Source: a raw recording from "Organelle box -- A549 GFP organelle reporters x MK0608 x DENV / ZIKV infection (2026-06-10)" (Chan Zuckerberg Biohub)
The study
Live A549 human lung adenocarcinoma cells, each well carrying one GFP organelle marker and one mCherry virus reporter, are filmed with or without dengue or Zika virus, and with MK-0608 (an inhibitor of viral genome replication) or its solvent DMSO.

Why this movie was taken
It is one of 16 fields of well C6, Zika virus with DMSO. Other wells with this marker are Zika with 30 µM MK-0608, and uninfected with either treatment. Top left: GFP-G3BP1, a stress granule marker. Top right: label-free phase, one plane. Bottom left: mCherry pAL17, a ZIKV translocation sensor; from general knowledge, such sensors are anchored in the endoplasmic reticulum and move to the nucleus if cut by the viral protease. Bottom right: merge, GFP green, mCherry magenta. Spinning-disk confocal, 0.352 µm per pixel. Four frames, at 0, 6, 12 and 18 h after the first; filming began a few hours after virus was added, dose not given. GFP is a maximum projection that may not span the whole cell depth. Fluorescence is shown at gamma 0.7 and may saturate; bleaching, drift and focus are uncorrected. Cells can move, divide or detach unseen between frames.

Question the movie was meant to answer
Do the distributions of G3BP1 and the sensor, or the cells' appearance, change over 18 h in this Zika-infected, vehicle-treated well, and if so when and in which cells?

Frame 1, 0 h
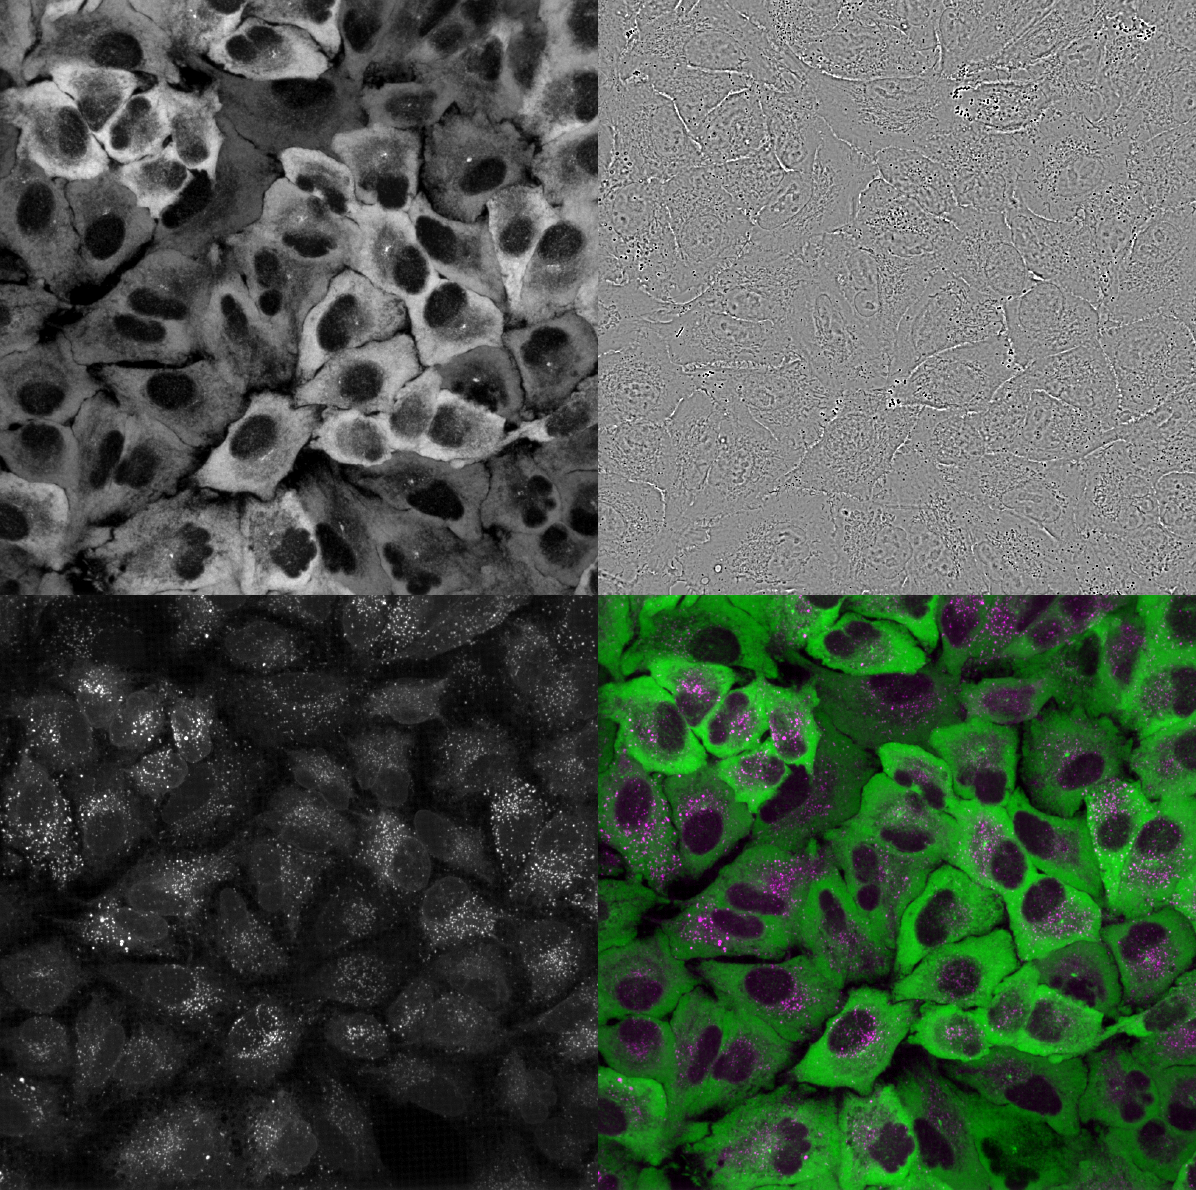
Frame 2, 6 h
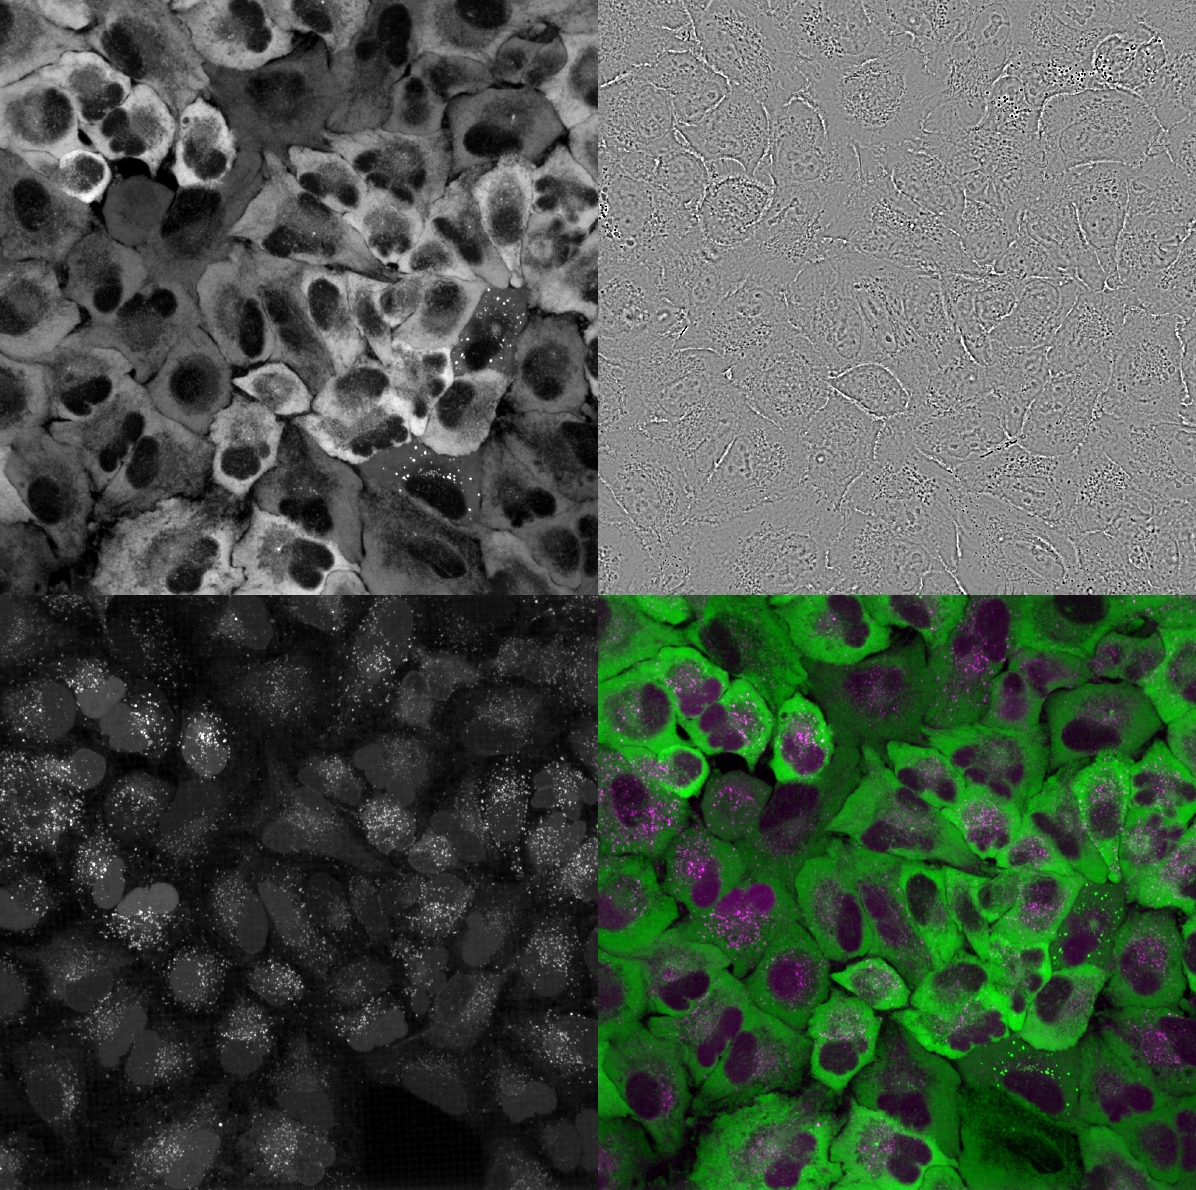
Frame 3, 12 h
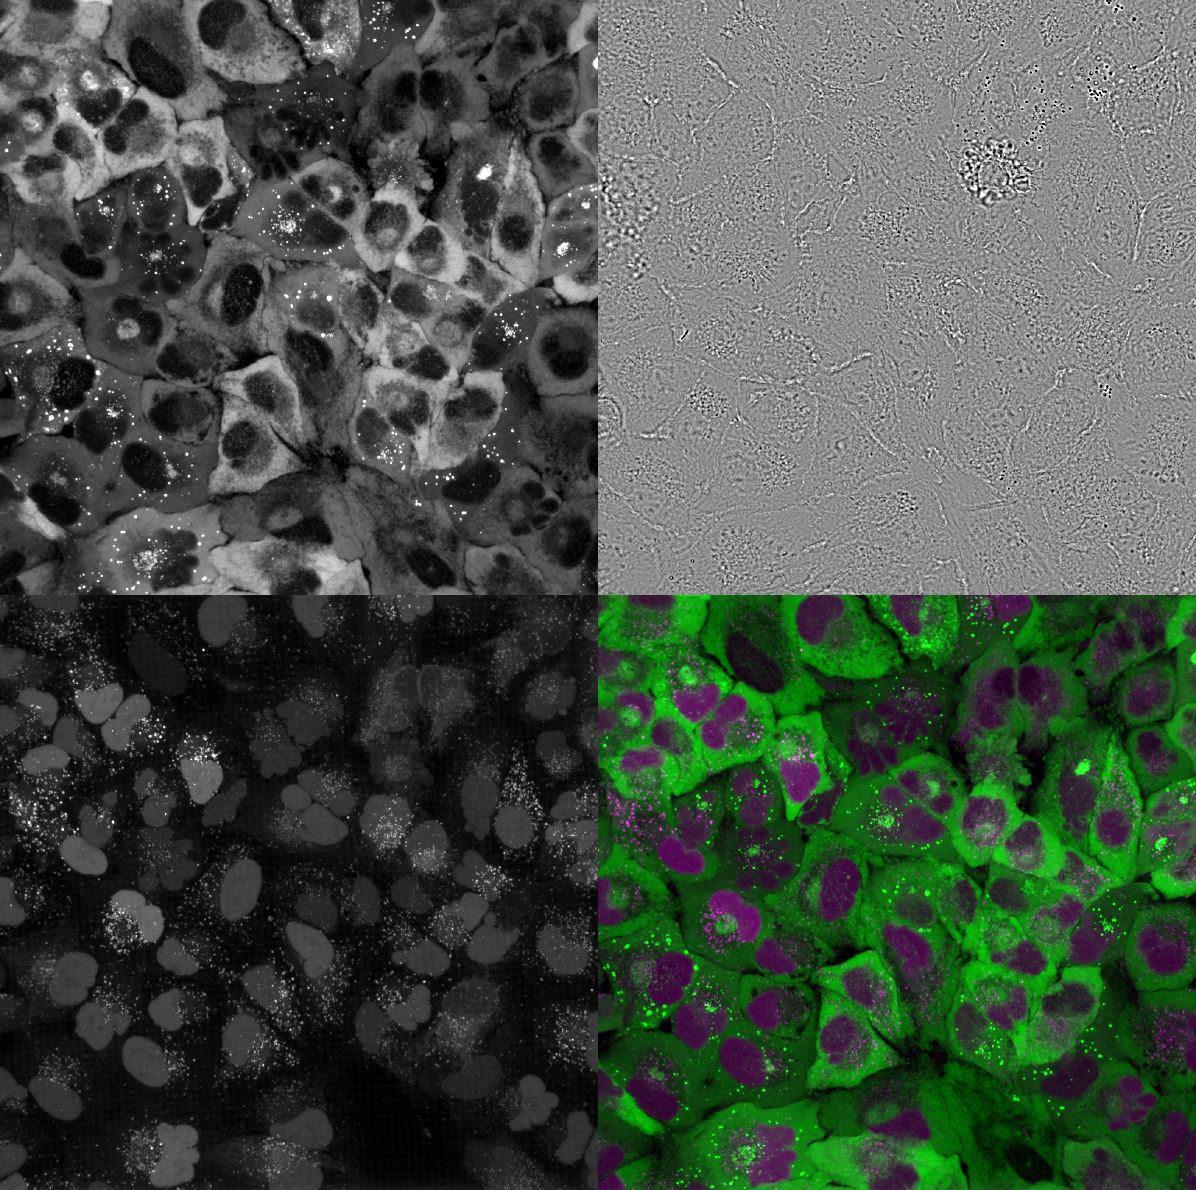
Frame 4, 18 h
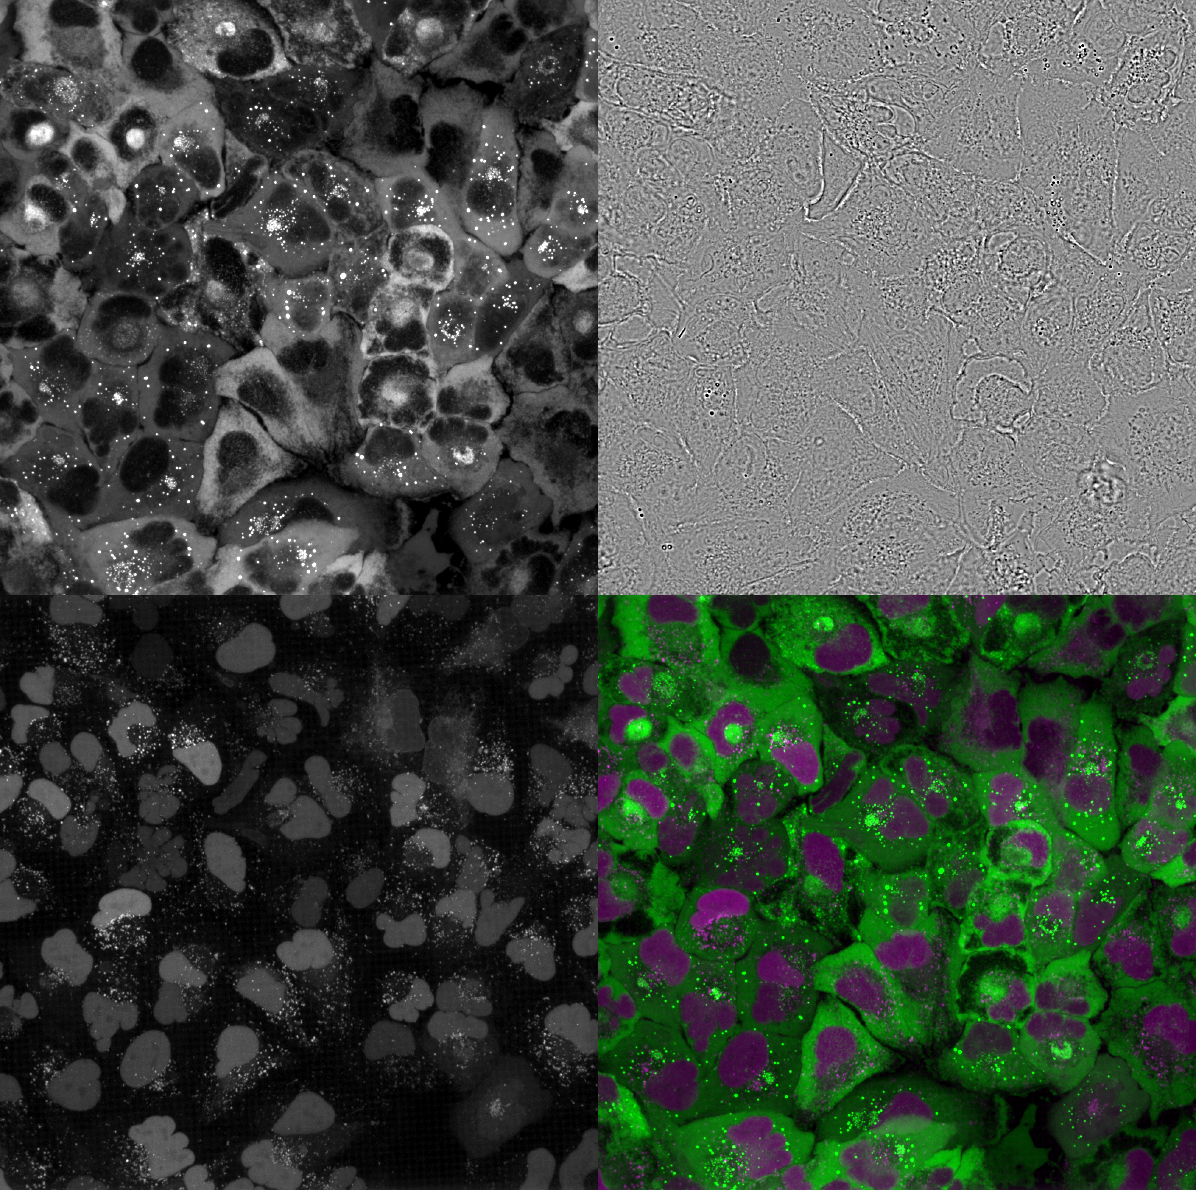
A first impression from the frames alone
G3BP1 forms a single juxtanuclear ring or patch that does not look like ordinary stress granules. Many cells gain one rounded G3BP1 structure in the nuclear bay, some ring-like with a paler centre. It is faint in two cells at 6 h and common by 12 h. Classical stress granules are many and scattered. The earlier notes say uninfected fields have the bays but not the rings, so the structure probably depends on infection. It could be G3BP1 on the edge of a replication or ER-membrane zone, a pericentrosomal aggregate, or G3BP1 squeezed between organelles. A ring would suggest an interior that excludes G3BP1, so its identity is worth establishing.

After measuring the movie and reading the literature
Zika cells gather G3BP1 beside the nucleus
In one well of Zika-infected lung cells, a stress-granule protein collects over about 12 hours into one rounded patch, sometimes a ring, beside the nucleus, probably where the virus is already known to copy itself.

What could not be tested comes first. There is no viral RNA, viral protein, ER or centrosome stain and no z-slice, so what the structure is, and whether it is hollow, is inferred. Nor do my counts prove dependence on infection: blinded scoring found smooth patches in 7 of 56 infected DMSO crops at 12-18 h and 1 of 28 uninfected ones, which is not significant.

What is seen: in Zika-infected, vehicle-treated A549 cells, GFP-G3BP1 gathers into one rounded body in the bay of the nucleus, barely at 6 h and often by 12 h. In four bays followed over time the core brightened in all four and passed the cytoplasmic reference in three; the clearest went 0.64, 0.74, 1.29, 3.43. Most are filled: only 4 of 22 hand-picked profiles have a clearly dimmer centre. A maximum projection could make a shell, torus or overlying material look alike, but does not itself explain the rise over time.

It recurs by eye in both other infected DMSO fields, all from one well, and not as a bright body in one Zika + MK-0608 field or two uninfected fields. Uninfected cells do hold faint look-alikes, two with core/ring near 2 and one of these at 1.27 of its cytoplasmic reference. Automatic counts did not separate the conditions and missed visible patches.

In the MK-0608 field, granules and nuclear sensor occur without a visible patch. This fits a need for genome replication, but delayed infection would look the same.

The likeliest identity is the viral replication compartment (about 60%). About 80% of Zika-infected A549 cells have one-sided replication clusters by 24 h, at the microtubule-organizing centre, and G3BP1 colocalizes with dsRNA in Zika-infected Huh7 cells. An aggresome at the same place is the main rival. The sensor puncta give mixed support: they were depleted in the core in 3 of 11 profiles at 12 h and 7 of 11 at 18 h.

Patches and granules may be linked. Of about 14 cells followed from 12 to 18 h, six had granules on the site later, four of them without obvious earlier granules; seven stayed smooth and one faded. Chance overlap was not tested.

Recruitment of G3BP1 to Zika replication complexes is already published (PMC6613768). What remains new is its live appearance in A549 and, tentatively, the order of patch and granules. The record has no paper.

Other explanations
1. Aggresome trapping G3BP1 at the MTOC, as sole cause (about 18%). For: same site, time window and cell line; compact very bright bodies at 18 h (B). Against: nothing here separates it; published aggresome markers colocalize with the replication cluster.
2. Stress granules or RNase L-dependent bodies massed in the bay (about 10%). For: granules occupy the site at 18 h in 6 of 14 cells, and one 6 h cell has ring and granules together (G). Against: some 12 h patches are smooth without obvious granules in that cell; the MK-0608 field has granules (4/14 blinded crops) and 0/14 patches.
3. Cytoplasm thickness, squeezing between organelles, or rounding (about 8%). For: faint look-alikes in both uninfected fields; weaker infected patches (D, E, nb4: peak/moat 1.5-1.6) are no stronger than look-alikes may be, though the metrics differ. Against, for bright ones: B reaches 3.43 and A 2.10 from about 0.6.
4. Enlargement of the normal small pericentrosomal GFP spot (about 4%). For: a bright spot in the bay of 5 of 14 uninfected DMSO crops, same location. Against: the spot is visibly far smaller.
5. mCherry bleed-through: unlikely. Bright mCherry puncta and GFP patch do not match in shape.

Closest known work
Nearest: PMC6613768 (opened, passages). Zika, Huh7, fixed: G3BP1 strongly colocalizes with dsRNA and sediments with ER-derived replication complexes. Same: G3BP1 at a replication site. Differs: other cell line, no time course in living cells.
PMC13288479 (opened, passages). Zika and West Nile virus, A549: one-sided replication cluster at the MTOC with aggresome markers. Same: cell line, site, time. Differs: fixed; G3BP1 described, in passages read, as stress granules in ~30% of West Nile-infected cells.
PMC10754076 (opened, passages). Live ER imaging of one perinuclear Zika replication compartment in HeLa. Differs: ER marker; no G3BP1 passage returned.
PMC10830107 (opened, passages). G3BP1 granules and RNase L bodies in A549. Differs: granules, not one patch.
PMC12282152 (abstract only). An arterivirus recruits G3BP1 to replication sites without stress granules.
Left as new: only the live appearance of the patch in A549 and the possible smooth-then-granular order (4-6 of about 14 cells).

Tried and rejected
Blob score and moat score marked mostly cytoplasmic strips and cell edges. The strictest moat count rose 71 to 132 in C6_3, 69 to 120 in C6_6 and 89 to 110 in C6_11, but also 49 to 75 with MK-0608; uninfected 83 to 43 and 77 to 68. It is not a patch count.
Bay-centred score: smooth detections at 18 h were 3, 3, 5 infected, 3 Zika + MK-0608, 7 and 3 uninfected, which taken at face value goes against the finding. It missed bright patches visible in its own overlay, so it fails its positive control. Its contrast 90th percentile was 2.33 infected, 1.38 uninfected, 1.28 MK-0608 (p = 0.017 and 0.08), but includes granular cells and treats cells as independent.
Blinded granule count: 19 of 56 crops in Zika + DMSO at 12-18 h, 0 of 28 uninfected, 4 of 14 Zika + MK-0608 at 18 h. One scorer, who had already seen the fields.
One chosen uninfected look-alike position showed no contrast (core/ring 0.73). F at 18 h withdrawn as a probable tracking error. A check failed and was rerun as a check.
Projection and excerpting: a maximum projection can turn a torus, shell or material above a bay into a ring or patch, and cannot show a hollow core. It does not by itself explain a time-dependent rise in the same bays. Saturation and gamma exaggerate visual contrast; measurements were linearised. Focus change was not tested.

